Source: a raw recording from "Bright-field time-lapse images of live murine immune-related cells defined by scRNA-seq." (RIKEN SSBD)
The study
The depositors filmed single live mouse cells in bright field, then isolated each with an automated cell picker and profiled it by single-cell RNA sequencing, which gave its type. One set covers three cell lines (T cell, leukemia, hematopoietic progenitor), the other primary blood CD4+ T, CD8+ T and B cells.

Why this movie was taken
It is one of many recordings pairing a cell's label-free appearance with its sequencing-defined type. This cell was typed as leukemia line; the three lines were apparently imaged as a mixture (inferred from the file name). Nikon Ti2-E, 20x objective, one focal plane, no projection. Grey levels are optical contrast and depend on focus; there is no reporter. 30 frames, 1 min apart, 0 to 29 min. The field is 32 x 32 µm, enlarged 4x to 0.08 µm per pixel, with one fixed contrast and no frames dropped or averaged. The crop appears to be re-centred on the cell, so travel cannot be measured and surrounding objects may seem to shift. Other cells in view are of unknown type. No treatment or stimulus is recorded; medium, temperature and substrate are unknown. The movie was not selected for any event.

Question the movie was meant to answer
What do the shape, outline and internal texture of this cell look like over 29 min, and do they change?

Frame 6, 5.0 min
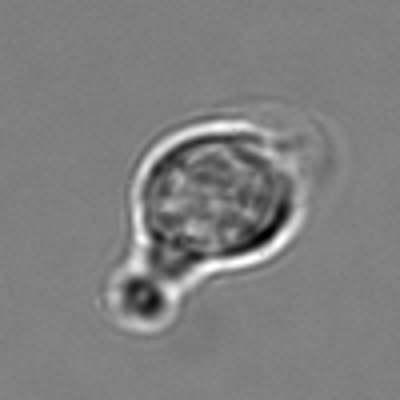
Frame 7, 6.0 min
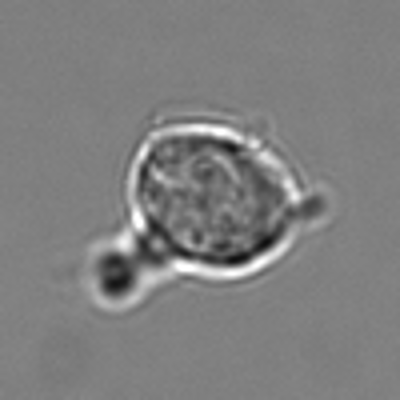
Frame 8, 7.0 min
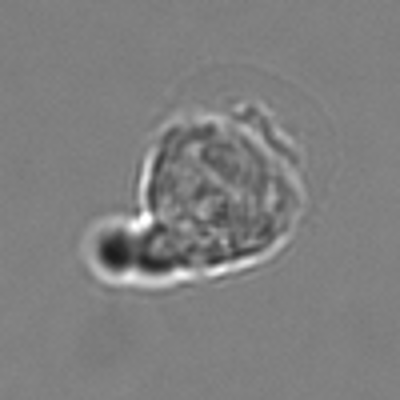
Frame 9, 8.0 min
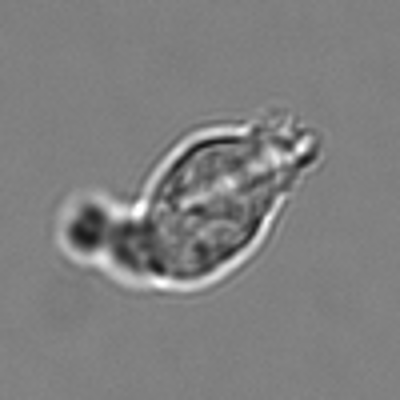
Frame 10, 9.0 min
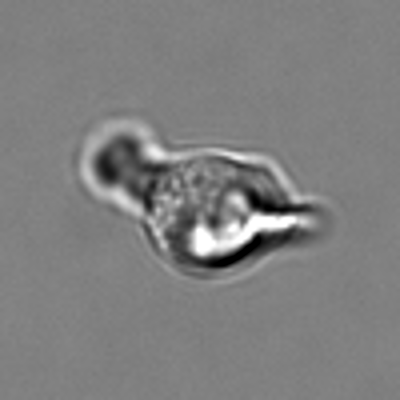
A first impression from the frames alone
Crawling stops about six minutes before polarity is lost. Earlier notes put net advance at about 10 µm in the minute to 6 min and a slip backward by 7 min. The tail persists to 12 min, opens into the body at 13 min and is gone at 14 min. The cell then stays rounded to the end. Arrest therefore preceded loss of the front-rear axis, so rounding did not cause the stop. Inference: a rear that failed to release, loss of traction under the front, a signalling change or light stress could each give this order.

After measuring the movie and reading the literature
A crawling cell gets stuck by its tail
In one film of one mouse leukemia cell, fast crawling stopped making headway at 6 minutes, when the tip of the tail stayed near one spot; the body swung around it for six more minutes, then the tail folded in and the cell became round and still.

This is one cell in one movie; none of five other movies shows a tailed crawler that arrests. What holds the tail cannot be tested, because there is no adhesion marker, height measurement or uncropped field.

The cell begins as a fast amoeboid crawler with a ruffling front and a knobbed tail. The depositors' crop follows it, so travel is hidden, but fixed background marks recover it. Fitting each frame to a background mosaic places 3-13 min within 0.5 µm of the frame-to-frame chain; 0-2 min cannot be placed. Re-centring therefore does not produce the result. Enlargement and fixed contrast cannot produce micrometre shifts, and no frames were averaged or projected; the 1-min interval does hide how the arrest began.

The body advances 16.6, 12.2 and 10.4 µm in successive minutes to 6 min, then slips back 3.8 µm by 7 min. The first reader's figures are right, and net advance ends at 6 min. But the body does not stop then. From 6 to 12 min it covers 29 µm for 7.3 µm net, and the outline centroid agrees. The tail tip, which had moved 9-15 µm per minute, recoils 3.5 µm with the body and then moves 1.4-2.5 µm per minute. Its scatter is 1.7 µm against 5.1 µm for the body. The cell swings through nearly 80 degrees about a point at, or about 2 µm behind, the tail knob. Protrusions persist opposite the tail to about 10 min. Body movement drops to 1 µm per minute or less from 12 min, the tail broadens at 13 min, and the cell is round from 14 min.

So the end of directed travel precedes loss of the front-rear axis by seven to eight minutes in this cell, and rounding did not cause it. Final immobility, however, begins as the body rounds.

A rear that failed to release is the simplest reading. Against certainty, the tail was not fixed during the first recoil, and loss of grip at the front would look almost the same; changing rim contrast at 7 and 9-11 min would fit a body leaving the surface. Flow is not excluded: a progenitor from the same plate number drifts straight at about 8 µm/min, though this cell's swing reverses. A whole-cell stop signal or light stress at 6 min fits less well with continued protrusion.

The record has no paper. The nearest work opened, filamin-A-null neutrophils (PMC3808352), already shows an active front with an unreleased rear. What is left is the timed sequence in one untreated cell.

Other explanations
(a) Front lost grip first, leaving the tail as the only attachment (about 25%; may coexist). For: body rim contrast changes at 7 and 9-11 min, consistent with a change of height, and the body swings freely. Against: nothing decisive.
(b) Medium flow or drift swings a tethered body (about 10% as main driver). For: plate8_44 drifts at about 8 µm/min with straightness 0.96. Against: in this cell the swing reverses (+6.4, -1.6, +3.8, -6.7 µm in y) and agreement with plate8_44 is weak (0.26, seven intervals); simultaneity unknown.
(c) Stop signal or light stress (about 10% as cause of the 6 min arrest). Against a full shutdown: protrusion and 2.5-7 µm/min movement persist. Light dose not recorded, not tested; could explain later rounding.
(d) Stage or re-centring artefact (<3%). Excluded as far as possible by the mosaic fit.
(e) Contact with the dark ball (<5%). Absent from its place at 6-8 min, in view from 12 min, about 14 µm from the tail; the arrest precedes its appearance. It is not known when between 8 and 12 min it arrived, so a role in the final rounding is not excluded.

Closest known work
Nearest: PMC3808352 (passages opened): filamin-A-null mouse neutrophils polarise and extend pseudopods normally but fail in uropod retraction through low RhoA/myosin. Same: active front, unreleased rear. Differs: mutant neutrophils; no swing-then-round sequence in the passages read. 
PMC9630475 (opened): H. pylori-infected human neutrophils, or Blebbistatin/Y-27632, give a uropod retraction defect with elongation; our cell does not elongate further (8-10 µm throughout).
PMC4848558 (opened): monocytes 'flutter' on 2D with low contact area; Rho/ROCK block gives elongated tails.
PMC8058417 (opened): lymphocyte rear can be stickier than front via VLA-4, the reverse via LFA-1; possible mechanism, coated substrates.
PMC10165398 (opened): partial loss of adhesion triggers interphase rounding; adherent cells.
PMC2928276 (opened): T-cell receptor stop signal through Rac, loss of uropod; no such stimulus recorded here.
PMC9090490 (opened): run-and-stop T-cell migration in 3D with uropod tracking.
Left as new: only the timed order in one untreated leukemia cell (tail pinned, about six minutes of swinging with polarity kept, then rounding).

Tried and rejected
Registration with a narrow cell mask gave false near-zero shifts before 5 min because the cell halo matched itself; a wider mask and a mosaic fit replaced it; a check failed on a coding error. The 19.6 µm shift at 0-1 min was not confirmed by the mosaic and is dropped. The tail finder is meaningless after 13 min, when no tail exists. Local-minimum tracking of the background spot before 12 min is contaminated by the cell and is not used for numbers. Shared clock-time arrest in plate8_44: not seen. Ball as shed tail: the knob is still attached at 12 min when the ball is already in view.

